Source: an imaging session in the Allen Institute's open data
# A motor cortex neuron that earned water by joining its neighbours' bursts

In this patch of mouse motor cortex, four cells burst together about every three seconds. They did so while the mouse sat with no task. They also burst within a tenth of a second of a tone, and they kept bursting at about the same rate whether the mouse was winning water or failing. In the same field of view was a fifth cell that had been wired to a water spout, so that its activity pulled the spout towards the mouth. This cell seldom fired alone. It joined some of its neighbours' bursts, mostly the long ones, and when it joined strongly enough the mouse drank.

The task is designed to show a single neuron learning. These twelve minutes show something else: a neuron behaving as part of a circuit whose pattern was there before the day's first trial. The mouse was fastest in the first minute and ended by missing nine trials of eleven. The four bursting cells kept their pace. The wired cell joined them less often, and it also grew dimmer under the microscope, so that the same activity bought less movement.

## The system and the experiment

Layer 2/3 of motor cortex combines input from the thalamus, from sensory cortex and from its own local connections, and passes the result to the deeper layers that command movement. A brain-computer interface lets an experimenter decide which of its cells matters. In other mice trained on this task, the chosen cell, called the conditioned neuron, raised its activity within tens of trials and did so more than its neighbours (Daie and colleagues, 2026, preprint).

Here a thirsty, three-month-old male mouse sat under a two-photon microscope focused 150 micrometres deep in primary motor cortex. Twenty-three hand-picked cells in one field of view were recorded 58 times a second, for 104 seconds of rest and then 67 trials. Each trial began with a brief tone, which after a hit was withheld until the conditioned neuron was quiet. Whenever that neuron's fluorescence exceeded a fixed threshold, the spout advanced at a speed proportional to the excess. Seven millimetres of travel within ten seconds, followed by a lick, gave water. There were 45 such hits and 22 misses. After trial 13 the gain, the speed obtained for a given brightness, was cut by 41%.

Activity is given as percent brightness above each cell's own slowly changing baseline, an indirect measure of spiking. The records do not name the indicator, the cell type or the mouse's earlier training. The mouse carried a Cas9 gene, but no gene editing is documented. Everything below comes from this one session unless another study is named.

## 1. Two groups of cells were in place before the task began

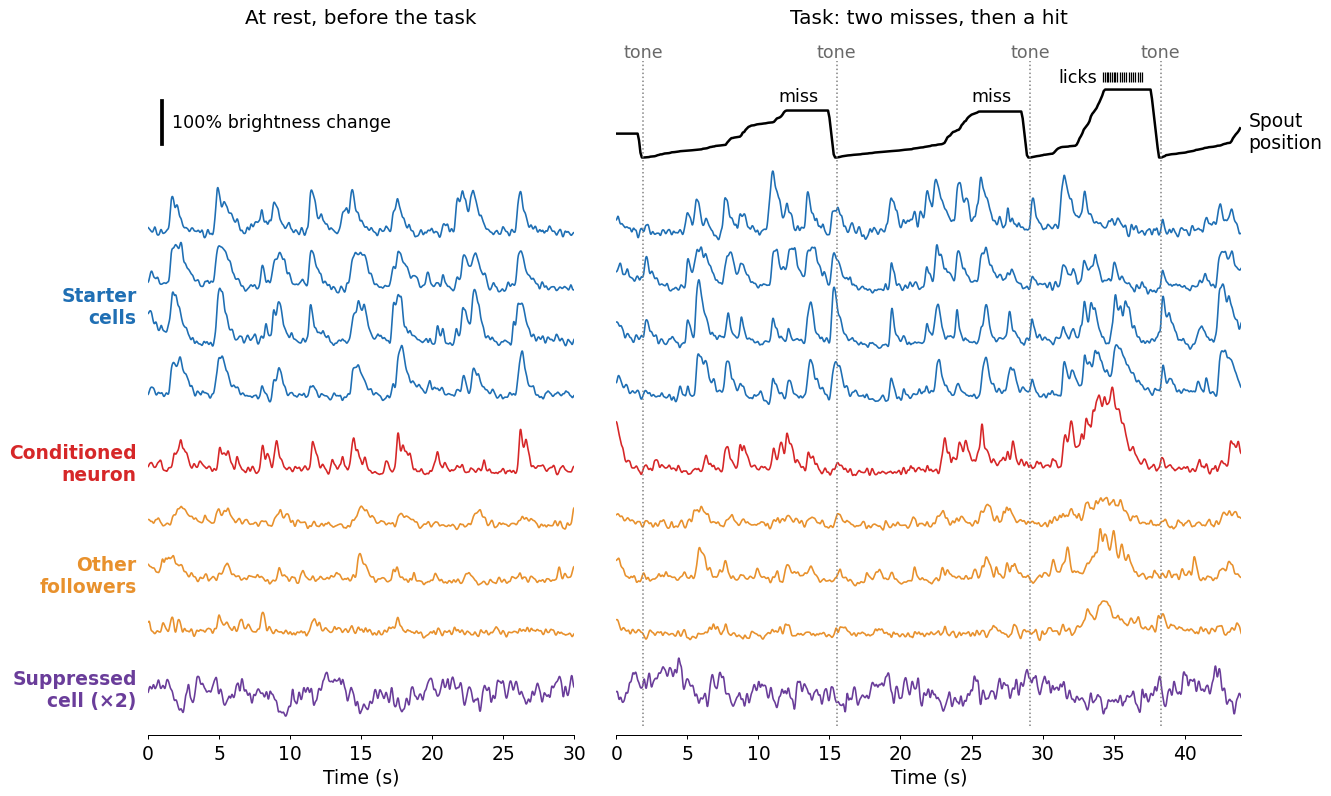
Nine of the 23 cells carried most of the shared activity. I call four of them starters, because they switch on abruptly at the start of each shared burst. Four others, including the conditioned neuron, are followers, which come in later and less reliably. The ninth dims when the rest brighten. The names describe timing and do not imply connections. Of the other fourteen, one fired rare large bursts and the rest gave weak signals.

At rest the starters produced 28 bursts, a median of 3.2 seconds apart and 1.3 seconds long. The spacing was far from clock-like. The conditioned neuron already moved with its three fellow followers, with correlations of 0.59 to 0.64 at rest and 0.61 to 0.72 in the task. Across all 253 pairs of cells, the pattern of who fires with whom was much the same in the two conditions (correlation 0.86).

The border between the groups was soft. One starter also tracked the followers closely, and the followers' coupling at rest owed much to three large joint episodes. Outside those, the conditioned neuron's correlation with its fellows was 0.3 to 0.4, against about 0.5 with three of the starters.

The simplest explanation is that each group shares an input tied to something the mouse does anyway. My guess is that starter bursts accompany brief bouts of whisking or fidgeting, and that followers need a larger or longer movement. The face was filmed, but licking is the only body movement examined here, so this remains a guess.

## 2. The tone triggers the starters, whatever happens next

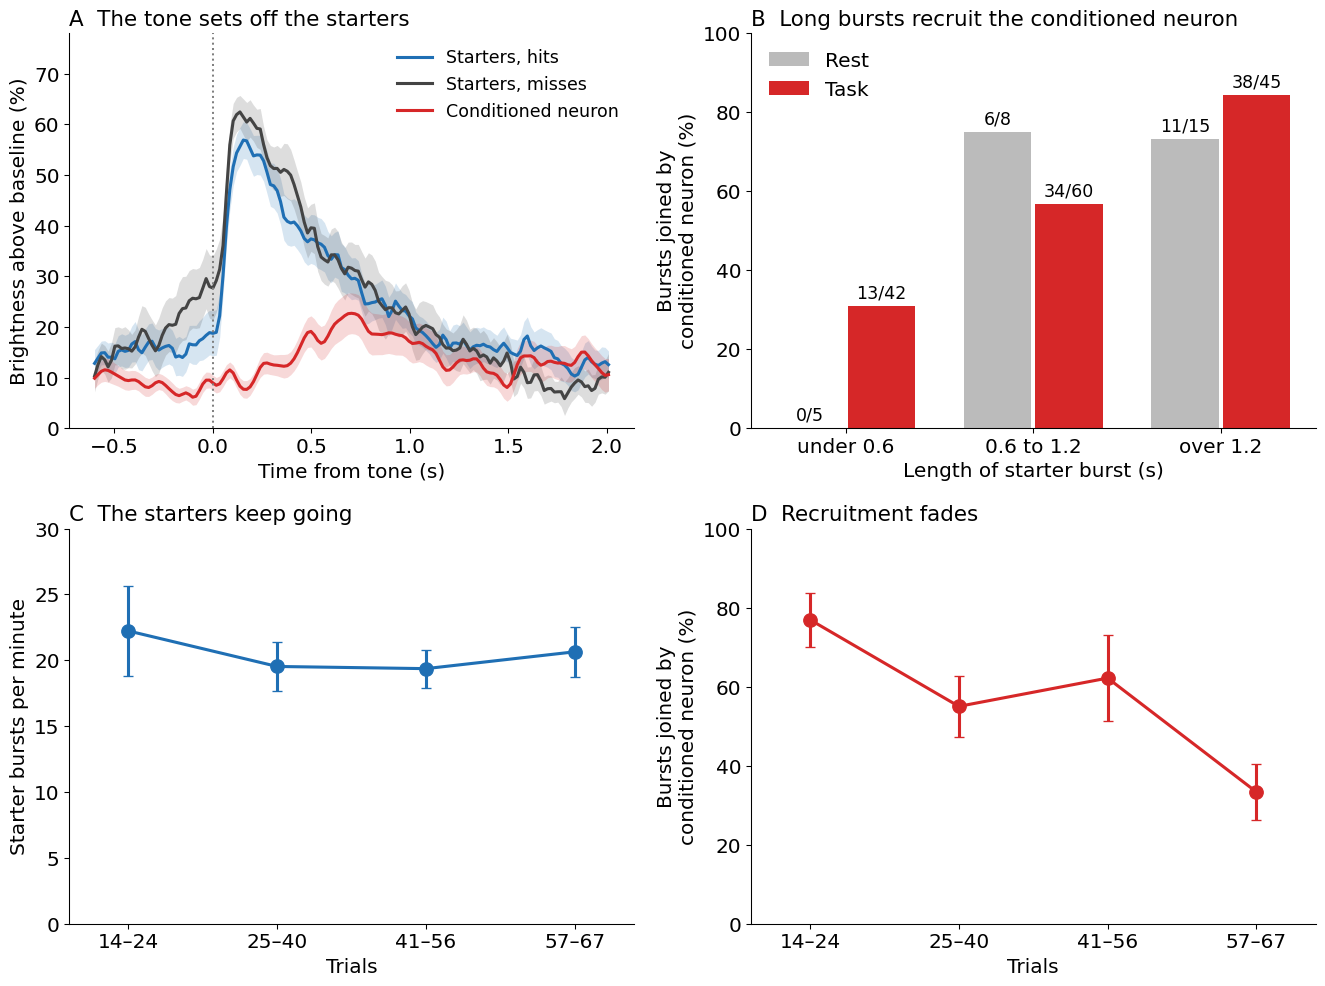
All four starters answered the tone (panel A). Their signals were halfway up after 61 to 69 milliseconds and peaked 26 to 54 percentage points above the preceding level. As a group they rose on 59 of 67 trials. The spout's motor is an unlikely trigger. The spout withdrew 0.3 to 0.8 seconds before each tone, and although the starters crept up during that time, their sharp step stayed locked to the tone. The spout also began to edge forward with the tone, but on the first trial the step came before it had moved.

The tone picked out the same cells as the onset of a spontaneous burst at rest (correlation 0.95 across all cells, 0.74 without the starters). A lull followed: new bursts began at 10 per minute in the second second of a trial, against 20 to 29 per minute later on. The tone therefore seems to set off an event that the circuit also produces unprompted.

This response did not foretell success. After the gain cut it averaged 37 points on hits and 35 on misses, and it was still 32 points during the last eleven trials. Nor did it usually reach the conditioned neuron. On trials 2 to 5, when the starters were already bursting before the tone, that cell rose by 84 points within a second, and water came in 1.1 to 1.4 seconds. From trial 8 onward its median rise was 4 points.

In other work, a go tone reaches motor cortex in about 20 to 25 milliseconds by way of the midbrain and thalamus (Inagaki and colleagues, 2022). That route would fit the timing here, allowing for a slow indicator. But sounds also evoke small body movements, which can account for apparent sound responses elsewhere in cortex (Bimbard and colleagues, 2023). The starters could be reporting either the sound or a twitch.

## 3. The conditioned neuron joins long bursts, and misses are not for want of bursts

Of the conditioned neuron's 125 large events during the task, 81% began inside a starter burst, although those bursts filled only 38% of the time. It typically became strongly active about a third of a second after the burst began. At rest the share was the same, 16 of 20 events.

Burst length mattered (panel B). Counting a burst as joined if the conditioned neuron rose 50% above baseline within a second, it joined 31% of mid-trial bursts shorter than 0.6 seconds, 57% of intermediate ones and 84% of those longer than 1.2 seconds. The gradient survived away from any licking (19%, 47% and 65%). At rest, with no spout feedback, it joined none of five short bursts and 17 of 23 longer ones.

After the gain cut, the starters burst 20.9 times a minute during hits and 19.6 times during misses, a difference well within chance. The conditioned neuron joined 80% of the bursts on hits and 30% on misses. That gap is partly built in, because its activity defines a hit. Bursts were longer on hits, 1.0 against 0.7 seconds, but most of that difference came from bursts close to licking.

From trial 14 the starters held steady at 19 to 22 bursts a minute (panel C), while the share joined fell from 77% in trials 14 to 24 to 33% in the last eleven (panel D). That fall partly restates the misses, and among bursts away from licking the trend could not be told from chance. Followers may have a higher threshold and need sustained drive to cross it, so that a modest loss of drive silences them first. The evidence for such a loss is mixed. The other three followers showed no decline during these bursts. But the starter most closely tied to the conditioned neuron weakened by a third, while another starter grew stronger. The bursts' make-up may have shifted, or the focus may have drifted.

## 4. Activity shifts from starters to followers as licking begins

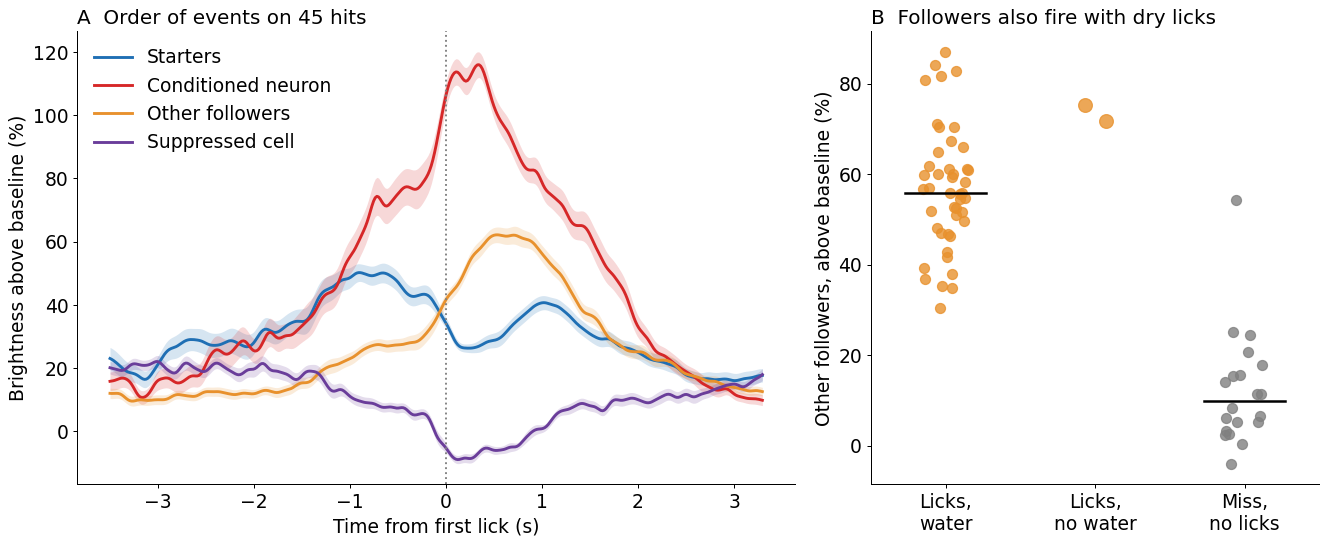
On average, hits unfolded in a set order (panel A). The starters reached a first peak 0.6 to 1.3 seconds before the first lick. The conditioned neuron climbed with them, as it had to for the spout to come within reach. It paused and then stepped up again at the lick, reaching about 115% above baseline 0.1 to 0.3 seconds after it. The other followers peaked at 0.4 to 0.7 seconds. The most dependable starter peaked ahead of the conditioned neuron on 41 of 45 hits. Two others rose again just as high about a second after the lick, and led on only about six hits in ten.

As the followers surged, one starter dropped sharply. It fell from 60% to 19% above baseline at the first lick and was back at 60% a second later. It dipped on 42 of 45 hits. The other three lost 4 to 11% of their brightness at that moment, no more than brain motion could explain, although two of them faded further as licking went on. Cells that rise together early in a burst can thus part company when licking begins. Local inhibition could do this, as could a switch from one movement to another.

The followers did not appear to need water. On 15 hits the tongue touched the spout about 0.3 seconds or more before water came, and the conditioned neuron had already stepped from 57% to 90% by then. Twice, the spout stalled just short when time ran out and the mouse licked the dry spout, in one case only once. The other followers reached 72% and 75% on those occasions, against a median of 56% with water and 10% after misses without licks (panel B). Two cases are few, but both point the same way.

Nor did the followers stay on for the whole bout. Licking ran at nearly seven licks a second for about 2.9 seconds, and they were most of the way back to baseline before it stopped. No cell clearly responded when a miss timed out. The followers seem to mark the launch of an action, such as reaching for the spout. If so, the interface contained a helpful loop: the conditioned neuron brought the spout near, the mouse went for it, and going for it drove the neuron through the last stretch.

## 5. One cell dims when the others fire

One cell dimmed around the first lick on all 45 hits, by 22% of its brightness on average. Its correlation with the conditioned neuron was −0.50 in the task and −0.36 at rest, and it dipped during 26 of the 28 resting bursts. Its dimming therefore accompanies the burst and requires neither tone nor reward.

Dimming is what a cell sliding out of focus would also do, and several weak cells did shift by 4 to 12% at the first lick, probably for that reason. About half of this cell's drop came at that same moment and could be motion. But it was already down 14 points half a second before the lick, when those cells had moved by 3 points or less. It may be a steadily firing neuron that is inhibited, or loses its drive, when the others become active. Such behaviour is known in whisker motor cortex, where about half of recorded layer 2/3 neurons reduced their firing at the start of whisking (Sreenivasan and colleagues, 2016).

## 6. A few cells carry nearly all that can be read out

The conditioned neuron's biggest swings were predictable from its neighbours. Their relationship to it at rest, carried over unchanged, accounted for 56% of its variance during the task, though only 13% away from licking. On held-out stretches of the task, the best fellow follower accounted for 46% and all 22 neighbours for 57%. In the second before water the conditioned neuron did exceed the prediction from rest, by about 30 points. Some excess is expected, since its own peaks trigger the water, and the excess did not grow with practice.

Behaviour could be read from similarly few cells. On a scale where 0.5 is chance and 1 is perfect, the best neighbour told licking from not licking with a score of 0.83, three scored 0.88 and all 22 scored 0.91. Three neighbours identified the last second before the first lick at 0.81, and adding more did not help. Single starters detected the tone at 0.77 to 0.87, and all four together did no better (0.86), probably because they share the same spontaneous bursts. The whole population's activity in the first second of a trial did not predict its outcome (0.55).

This redundancy is what a few common inputs would produce. It also suggests that the mouse had no need to single out one neuron.

## 7. The neuron did not compensate when the task became harder

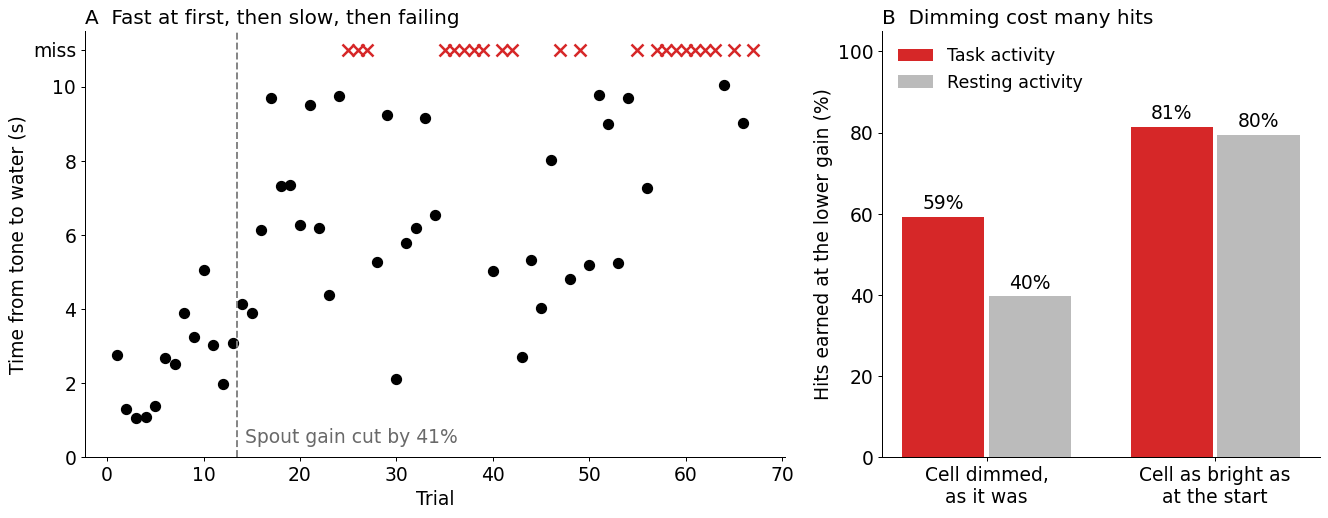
The first 13 trials were all hits, with a median wait of 2.7 seconds (panel A). Resting activity fed through the same rule would have taken 4.6 seconds, so the task seems to have engaged the cell at first. Slowing had begun even before the gain was cut. Over the next eleven trials the wait rose to 6.3 seconds, and restoring the old gain to that same activity would have saved only about 0.6 seconds. The cell's big bursts were coming later. Of the remaining 43 trials, 21 were hits.

The successful burst did not grow to meet the new demand. It peaked at 128% above baseline before the cut and 125% after. The cell's average activity during trials fell from 43% in the first 13 to 15% in the last eleven, against 23% at rest. The starters' average fell too, by about two fifths, and both falls partly reflect how much of a short trial the winning burst fills. Thirst had not obviously faded, as the mouse gave about 17 licks per reward early on and 21 at the end.

Part of the failure was probably optical. All 23 cells dimmed over the session, by a median of 13%, and the conditioned neuron dimmed by 17%. Bleaching or a slow change of focus is the likely cause. The threshold had been set almost exactly at the cell's starting baseline, so even small flickers nudged the spout forward. The threshold never moved, and the baseline gradually sank beneath it. Had the cell kept its early brightness, the same activity would have turned 12 of the 22 misses into hits and raised the hit rate after the cut from 59% to 81% (panel B).

Resting activity at that brightness would have scored 80%. With the cell dimmed it would have scored 40%, below the mouse's 59%, but the two halves of the short rest period gave 73% and 16%. It is therefore unclear whether, after the cut, the task added anything to what the circuit did unprompted. This does not contradict the learning seen in other mice. The session was brief, the signal was weakening, and on about a quarter of trials, hits and misses alike, the spout lagged the neuron by more than 0.2 seconds instead of the usual 0.05.

## How far the picture can be trusted

The main signals are unlikely to be artefacts. Sideways brain motion stayed within about 4 micrometres nearly throughout, although licking did bring small shifts both sideways and in depth. Measured motion, sampled only once a second, accounted for 5 to 19% of the variance in the nine main cells. The cells did not share frame-to-frame noise, as they would if one cell had been outlined twice. Glow from surrounding fibres was not removed and may inflate the correlations. It cannot easily explain cells that move in opposite directions, and the followers' coupling weakened only slightly once the signal common to the weak cells was allowed for.

The cells were chosen by hand, so four starters in 23 is no estimate for the cortex at large. Arousal and body movement remain open explanations for both groups, and earlier training could have shaped them. What the session shows is an order of events: a frequent burst in one group, a less reliable recruitment of a second, and a reward that depended on that second step. If the same arrangement holds in mice that do learn, the thing to watch is whether training makes that step more reliable.

